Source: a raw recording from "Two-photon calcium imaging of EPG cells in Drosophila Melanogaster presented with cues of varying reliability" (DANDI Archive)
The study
The authors image EPG neurons, the head-direction (compass) cells of the Drosophila central complex, in head-fixed flies walking on an air-supported ball, and ask how the reliability of visual and wind cues shapes the head-direction signal and how cues are combined and learned.

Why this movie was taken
It is one of many recordings, not chosen for what it shows. A bright stripe rotates around an adult female (60D05/GCaMP7f) in open loop, independent of her turns; its speed, direction and position are not recorded. GCaMP7f brightens with calcium, a proxy for activity. The protocerebral bridge, a row of glomeruli in which each half maps the full circle of directions, runs across the frame. Top: two-photon fluorescence, mean of 12 planes. Bottom: same view, rise above each pixel's 20th percentile, more smoothed; leftover brain movement also shows there. The clip runs 0 to 29.88 s, 138 frames about 0.22 s apart, two volumes averaged per frame. Rigid in-plane motion correction; depth is lost in the plane average; the view may be rotated or mirrored; scale not recorded. Ball heading, logged every 1 s to 27 s and not displayed, changed by a net 531 degrees, mostly in one direction with brief reversals.

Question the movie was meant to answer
How is EPG activity distributed along the bridge, and does it change over time while the stripe rotates and the fly turns?

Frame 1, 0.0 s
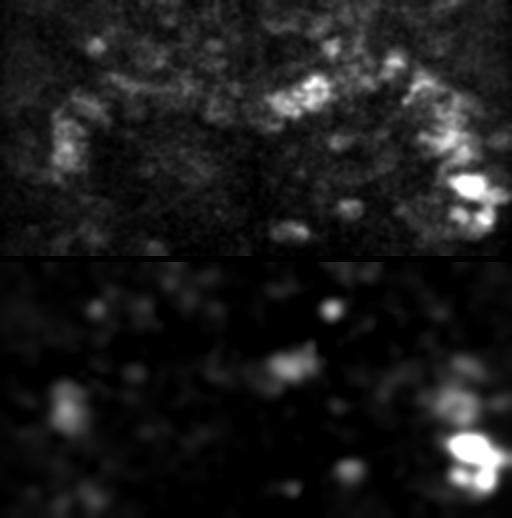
EPG neurons form the fly's compass. Known anatomy: their dendrites tile the ring-shaped ellipsoid body, and their axons fill glomeruli in the protocerebral bridge, where each half repeats the full circle of directions. In other work, recurrent excitation and broad inhibition hold one activity bump on the ring, seen as matched peaks in the two bridge halves. Self-motion signals shift the bump, while ring neurons carrying visual and wind information anchor it through plastic inhibitory synapses. Here a stripe rotates regardless of the fly's turns, so vision and self-motion can disagree; the recording asks which EPG axons are active as this happens.

At this moment EPG calcium is uneven along the arched bridge. GCaMP7f is raised in the outer limb of one half and in the medial glomeruli just across the midline, both also above their own baseline. Glomeruli eight apart share a direction, so this pairing could be two copies of one bump. The opposite outer limb is moderately active as well, perhaps because the direction map wraps there. The intense cluster beyond that limb and the isolated round spots are probably EPG cell bodies, though terminal glomeruli cannot be excluded for the cluster. One frame cannot show whether the pattern moves.

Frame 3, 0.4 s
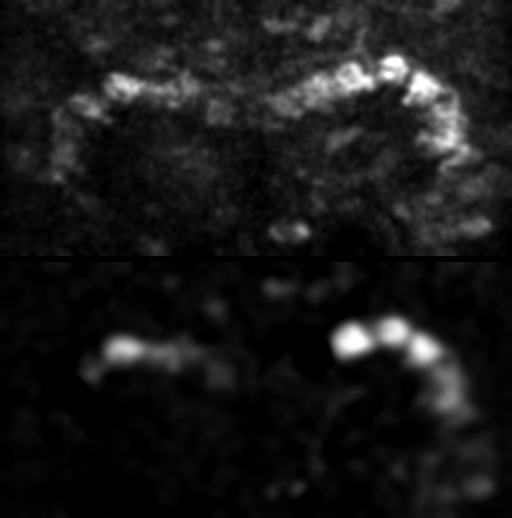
EPG activity is redistributing along the bridge in both halves, probably because the compass bump is moving. In one half calcium drains from the outer limb and rises at the shoulder and glomeruli nearer the midline. In the other half the medial glomeruli dim while three mid-row glomeruli brighten. Both shifts run the same way along the bridge, as expected of two copies of one direction map. From 0.2 to 0.4 s the mid-row gain continues and the far outer limb begins to fade, so the change is more than a single-frame jump. In other work, P-EN neurons drive such shifts during turns and ring neurons drive them by vision; which acts here is unknown.

Correction: the intense cluster and most isolated spots vanished together within 0.2 s, too abruptly for a typical GCaMP7f decay. They probably reflect a depth shift, so 0.0 s is a poor reference for the size or speed of the bump's movement.

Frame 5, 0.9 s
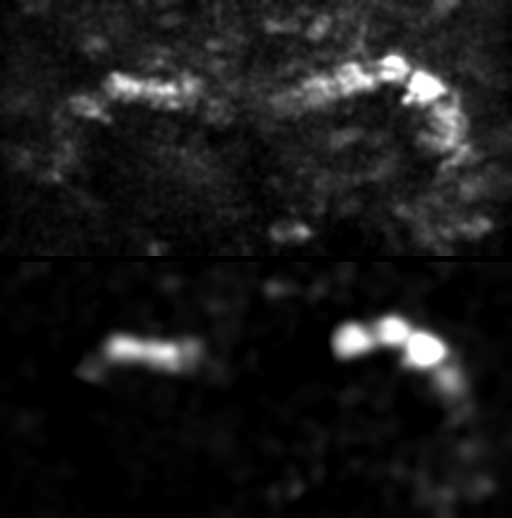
The EPG bump is gathering into a stronger pair of peaks, and its weight is still creeping the same way along the bridge in both halves. In one half the shoulder glomerulus stays strong while the neighbour nearer the midline catches up with it. In the other, the lead among three active glomeruli passes outward, and the outermost of them becomes strongest by 0.7 s and stays so. The innermost dips and recovers, so there is no steady loss behind the peak.

The glomerulus just ahead of each peak gains calcium too: the next one outward in the second half, and the next one toward the midline in the first. Only the far ends fade, at the second half's outer tip and the first half's midline end. This fits a bump that moves into its neighbours while more distant activity dies away. Leftover calcium from an earlier bump position may be decaying there, or broad inhibition may be suppressing neurons outside the bump; these frames cannot separate the two. The matching changes across the midline strengthen the two-copies reading, although whether the fly's turn or the stripe drives them remains unknown.

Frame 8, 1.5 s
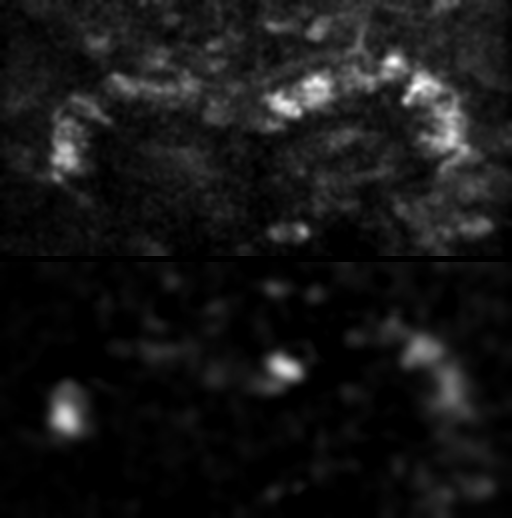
The EPG bump is leaving its old direction and re-forming elsewhere on the compass. From 1.3 s calcium rises together in two places, the first half's outer limb and the second half's medial glomeruli just across the midline, and by 1.5 s these lead. That is the pairing seen at 0.0 s, which supports it having been two copies of one bump. Isolated spots stay steady, so a depth shift is an unlikely cause.

In the second half the old peak fades from its inner glomerulus outward, while the outer limb holds up longest. That order fits continued travel in the same direction, off the outer end of the map and back in at the midline. Simple backtracking is less likely, since the inner glomeruli should then brighten. A jump, with the new bump suppressing the old through shared inhibition, remains possible: the first half shows only a faint extension toward the midline. Part of the fading signal is probably residual calcium. The ball had turned only about 14 degrees by 1 s and 34 by 2 s, so the fly's own turning can hardly account for the move; the stripe is the likelier driver.

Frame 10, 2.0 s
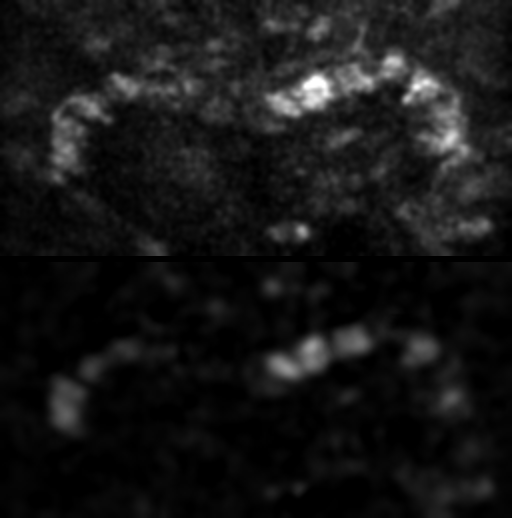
The EPG bump is moving on around the compass, in the direction it took before 1.5 s. In the second half, calcium recruits glomeruli in order from the midline outward: the second joins the innermost by 1.7 s and the third by 2.0 s, while the innermost fades until the second matches it. In the first half the outer limb dims as the shoulder and the next glomerulus inward brighten weakly. These matched shifts strengthen the earlier reading of continued travel with wrap-around, though they do not exclude a jump at 1.5 s.

The leading edge advances about one glomerulus per 0.22 s, roughly 200 degrees per second if each spans 45 degrees. The ball turned only about 20 degrees between 1 and 2 s, so a fast turn by the fly is an unlikely cause and the stripe a plausible one. The peaks are now broader and lower, probably because activated axons clear calcium slowly and the bump crosses more than one glomerulus within a frame. The second half's outer limb nearly emptied by 1.7 s; its slight return is too small to interpret.

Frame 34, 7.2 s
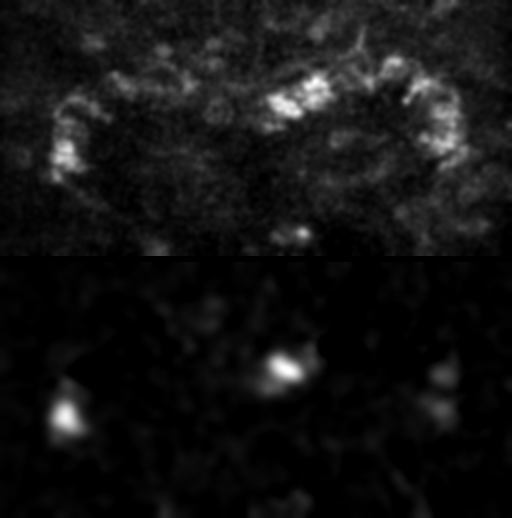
The EPG bump has gone round a repeated cycle since 2.0 s. It has returned to the pairing of the first half's outer limb with the second half's innermost glomerulus at about 3.5, 5.4 and 7.2 s, with mid-row peaks in between (2.4, 4.1 and 6.1 s). Each outward leg runs the same way: the second glomerulus leads by 5.7 s and the third and fourth by 6.1 s.

The way back varies. Near 3.0 s the second half's outer limb and the first half's midline glomeruli brighten together before the medial pair re-forms, a forward wrap with two matched copies. Near 4.8 and 6.5 s both peaks instead weaken and spread, and the second half's second glomerulus reactivates behind the peak while the outer limb also brightens. Residual calcium cannot explain that reactivation; the bump may have briefly slipped back or split. Part of the later dimming may be a slow depth shift, since spots beside the bridge begin to fade from about 6.3 s.

A full lap in about 1.9 s would be about 190 degrees per second. The ball turned only about 36 degrees from 5 to 7 s, so the stripe, not a fast turn, is the likely driver.

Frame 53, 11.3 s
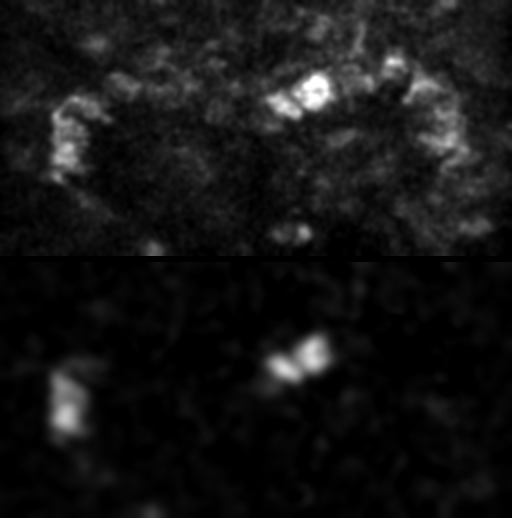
The EPG bump is still cycling at a nearly constant pace. At 11.3 s the second half's two innermost glomeruli and the first half's outer limb lead, the same state as at 9.4 s, and the tight medial pairing forms at 9.2 and again at about 11 s. The two laps since 7.2 s therefore keep the 1.9 s rhythm, about 190 degrees per second for full circles. The ball turned only about 55 degrees over both, so the rotating stripe, acting through ring neurons, is the more likely driver, though its speed is unrecorded.

The first lap is the clearest full circle so far. From mid-row at 8.1 s calcium runs outward until the outer limb dominates at 8.5 to 8.7 s, the first half's midline glomeruli brighten as its copy, and the glomeruli behind the peak stay silent. Spots beside the bridge dim between about 7 and 9.5 s, so the brain has shifted in depth and peak heights there are less reliable than their order.

The second lap is less tidy. At 9.6 s the outer limb and the first half's midline copy reactivate together, as if the bump slipped back across the wrap; by 9.8 s strong peaks sit mid-row. Activity then spreads both ways along the row, fading by 10.7 s before it re-forms medially. Competing inputs may briefly loosen the bump before inhibition restores one direction.

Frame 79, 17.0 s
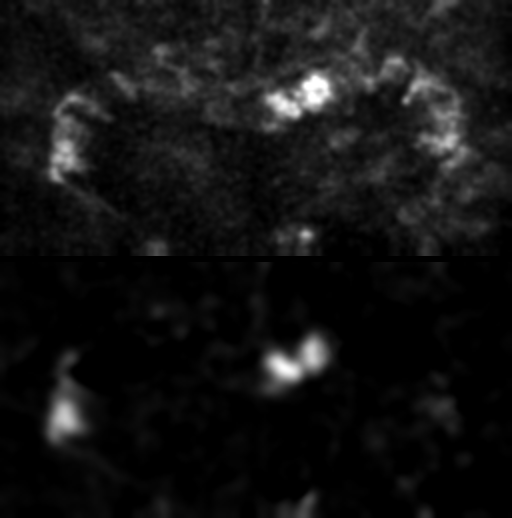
The EPG compass keeps cycling at the same pace: the medial pair returns at 13.1, 14.8 and 16.8 s, and at 17.0 s the second half's two innermost glomeruli and the first half's outer limb lead, as at 11.3 and 15.0 s. Between 12 and 13 s the ball turned back by about 38 degrees, yet the bump kept moving forward on time. That favours a steady driver such as the stripe over the fly's own turning.

The route back differs between laps. At 12.4 to 12.9 s the bump wraps forward cleanly, through the second half's outer limb and the first half's glomeruli toward the midline. At 14.2 to 14.4 s almost the whole bridge is weakly active, and glomeruli behind the peak are as active as those ahead. By 16.1 s the outer limb carries the main peak with a faint first-half midline copy, while the second half's second glomerulus also rises, before the innermost. Forward travel should light the innermost first, so this is better read as a split or brief slip back than as early recruitment of the next heading.

The bump again holds and steps: medial until 15.3 s, mid-row by 15.5 s. From about 15.3 s spots beside the bridge dim, so a depth shift may exaggerate the outer peak at 16.1 s. Weaker visual anchoring at that stripe position could also spread the bump.

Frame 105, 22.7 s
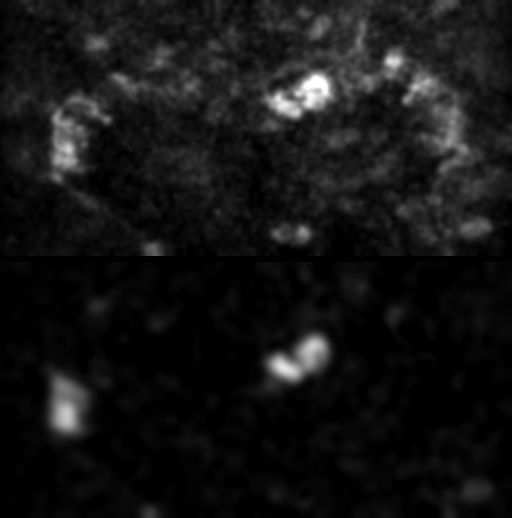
The EPG compass is still running the same cycle. The medial pair returns at about 18.5, 20.7 and 22.7 s, three laps that average 1.9 s although single laps vary by about 0.2 s. The ball's turning does not set the pace. If the stripe drives this, its direction still maps onto the same EPG neurons, as expected if ring-neuron synapses hold a stable learned map (PMC12724720).

The uneven movement also persists. The bump stays mid-row for more than a second from 19.1 s, then crosses weakly and broadly. It holds mid-row, compact and strong, from 21.2 to 21.8 s, then spreads along most of the second half and weakens. The outer limb and innermost glomerulus share activity at 22.2 s; by 22.5 s the outer limb is almost silent. These sites neighbour each other on the ring, so this is probably one broad bump crossing the wrap rather than two headings.

A fast sweep with lingering calcium would broaden the signal, but is probably not the whole cause. In another recording of this fly, with laps three times slower, activity is also weak and spread for over a second between the same two holding places. Spots beside the bridge recover by about 18.5 s, so a depth shift does not explain the spread at 22 s.

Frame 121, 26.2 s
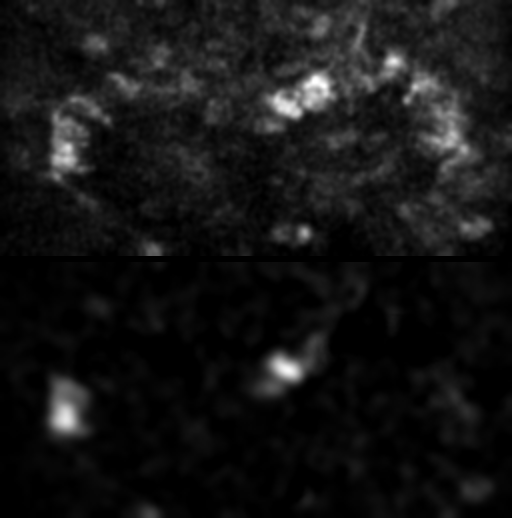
The EPG compass keeps its roughly 1.9 s rhythm and peak strength: the second half's innermost glomerulus and the first half's outer limb dominate at 24.2 and 26.2 s. The return to that pair, however, no longer looks like forward circling.

The first return runs largely backward. From strong mid-row peaks at 23.3 s, activity passes in the second half to the second glomerulus by 24.0 s and the innermost by 24.2 s, while the outer limb stays weak. In the first half it passes from the shoulder back toward the outer limb over the same frames. The matched retreat in both halves points to the bump itself reversing.

The next return takes two paths. The bump reaches the third and fourth glomeruli by 25.1 s. The outer limb then brightens to 25.7 s, while the inner peak runs backward, leading at the second glomerulus by 25.7 s and the innermost by 26.0 s. In the first half, the shoulder fades as the outer limb recovers, matching the retreat, and the midline glomeruli brighten faintly, matching the forward path. A split fits best.

Spots beside the bridge are steady, so a depth shift is unlikely. The stripe may fall where it drives the compass weakly, leaving recurrent or self-motion inputs to carry the bump either way until inhibition leaves one medial peak. A stripe that itself reverses remains possible.

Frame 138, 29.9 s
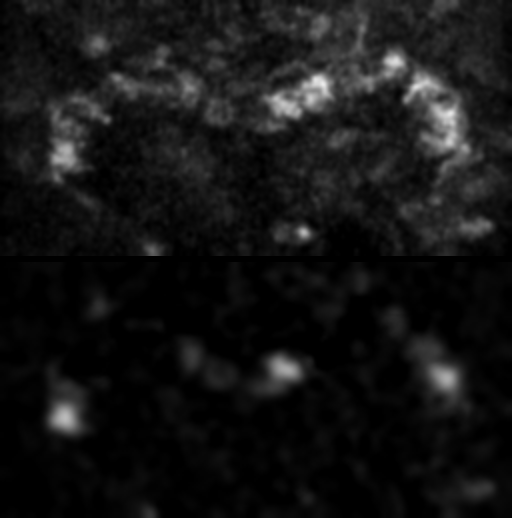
The EPG bump keeps its rhythm to the end but returns by different routes: two cycles fit since 26.2 s, with the medial pair back at about 28.3 s and re-forming at 29.9 s. The first return is mostly backward or diffuse. From strong mid-row peaks at 27.0 to 27.3 s, activity spreads inward to the second half's second glomerulus by 27.5 s, with a weaker rise in the outer limb; nearly the whole row is faint by 27.9 s, and the medial pair then leads at 28.1 s.

The last lap passes forward across the wrap. The two innermost glomeruli hold until 28.6 s; the lead then passes to the third and fourth, the fifth by 29.2 s and the outer limb by 29.7 s. The first half follows from outer limb to shoulder to midline. At 29.9 s two pairs coexist: the second half's outer limb with the first half's faint midline glomeruli, and the usual medial and outer-limb pair. They are neighbouring directions on the ring, so the handover is probably caught midway.

Even here the bump loosens. Activity peaks at 29.2 s, then spreads weakly along almost the whole bridge by 29.7 s. Medial glomeruli, nearly silent at 29.2 s, rise together then, so residual calcium and frame averaging cannot explain it. Visual drive may weaken at this stage, perhaps with the stripe behind the fly, so that the bump can go on or fall back before inhibition re-forms it.

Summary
EPG neurons carry a compass bump, expected from other work as one copy in each half of the bridge (PMC5440168, PMC9477501). Recurrent excitation and inhibition are thought to hold it, while visual and self-motion inputs move it. Here paired peaks cycled throughout. The first half's outer limb and second half's innermost glomeruli led together (1.5, 7.2, 11.3, 17.0, 22.7 s). Activity then passed outward through the second half to mid-row, and from outer limb to shoulder in the first, in every cycle.

The rhythm was regular: 16 mid-row bursts about 1.9 s apart, from 0.2 to 28.7 s, without progressive loss. Full circles would mean about 190 degrees per second, but not every cycle was clearly one. Of 15 returns to the medial pair, about six ran forward across the wrap (clearest at 8.5 s), six were mixed or diffuse (such as 6.5 and 14.4 s), and three, from 23.3 to 28.1 s, ran largely backward or split. The stripe is the likely driver: the fly's turn per cycle ranged from about -9 to 76 degrees without changing the period.

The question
The movie largely answers it. EPG activity is concentrated in matching places in the two halves, usually a few glomeruli wide, and it moves repeatedly along the bridge. The frames at 1.5, 7.2 and 22.7 s show the medial and outer-limb pair; 29.9 s shows two neighbouring pairs during a handover. The kymograph shows the rhythm lasting to the end, although one glomerulus alone cannot show the direction of travel. Brain depth changes at 0.0 s and from about 6.5 to 9.5 and 15.3 to 18.5 s make signal heights there less reliable.

Cause is inferred, since stripe position is unrecorded. Two other recordings of this fly with a rotating stripe show equally regular cycles of about 5.9 and 11.8 s in the opposite direction; in the slower one the bump kept moving while the ball turned only about 4 degrees in 10 s. That strongly favours vision over turning. Why some returns reverse is unresolved.

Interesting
1. The bump repeatedly loosens between its mid-row and medial positions, and can then go on or fall back. In this fly's 5.9 s recording it is also weak and spread there for over a second, so speed and slow calcium alone are unlikely causes. The stripe may pass where it anchors the compass poorly. Confidence is high for the pattern, low for the cause. Logging stripe position and silencing ring neurons would test this.

2. The third glomerulus starts its bursts regularly, but they last from about 0.8 s (15.3, 17.2, 28.7 s) to 1.2 s (22.8 s). Vision may set the rhythm while the route of return changes dwell time. The short bursts near 15 to 17 s coincide with a depth shift, though the one at 28.7 s does not. Confidence is moderate for the variation, low for the cause. Compare burst duration with finely sampled turning, and repeat while silencing P-EN neurons.

3. The first half's midline copy looks fainter than its second-half partner, but relative to its own baseline it rises about as much (roughly doubling at both ends). Expression or plane sampling is therefore the likelier explanation than unequal activity. Confidence is moderate. Per-plane traces across flies, with a static reference label, would decide.

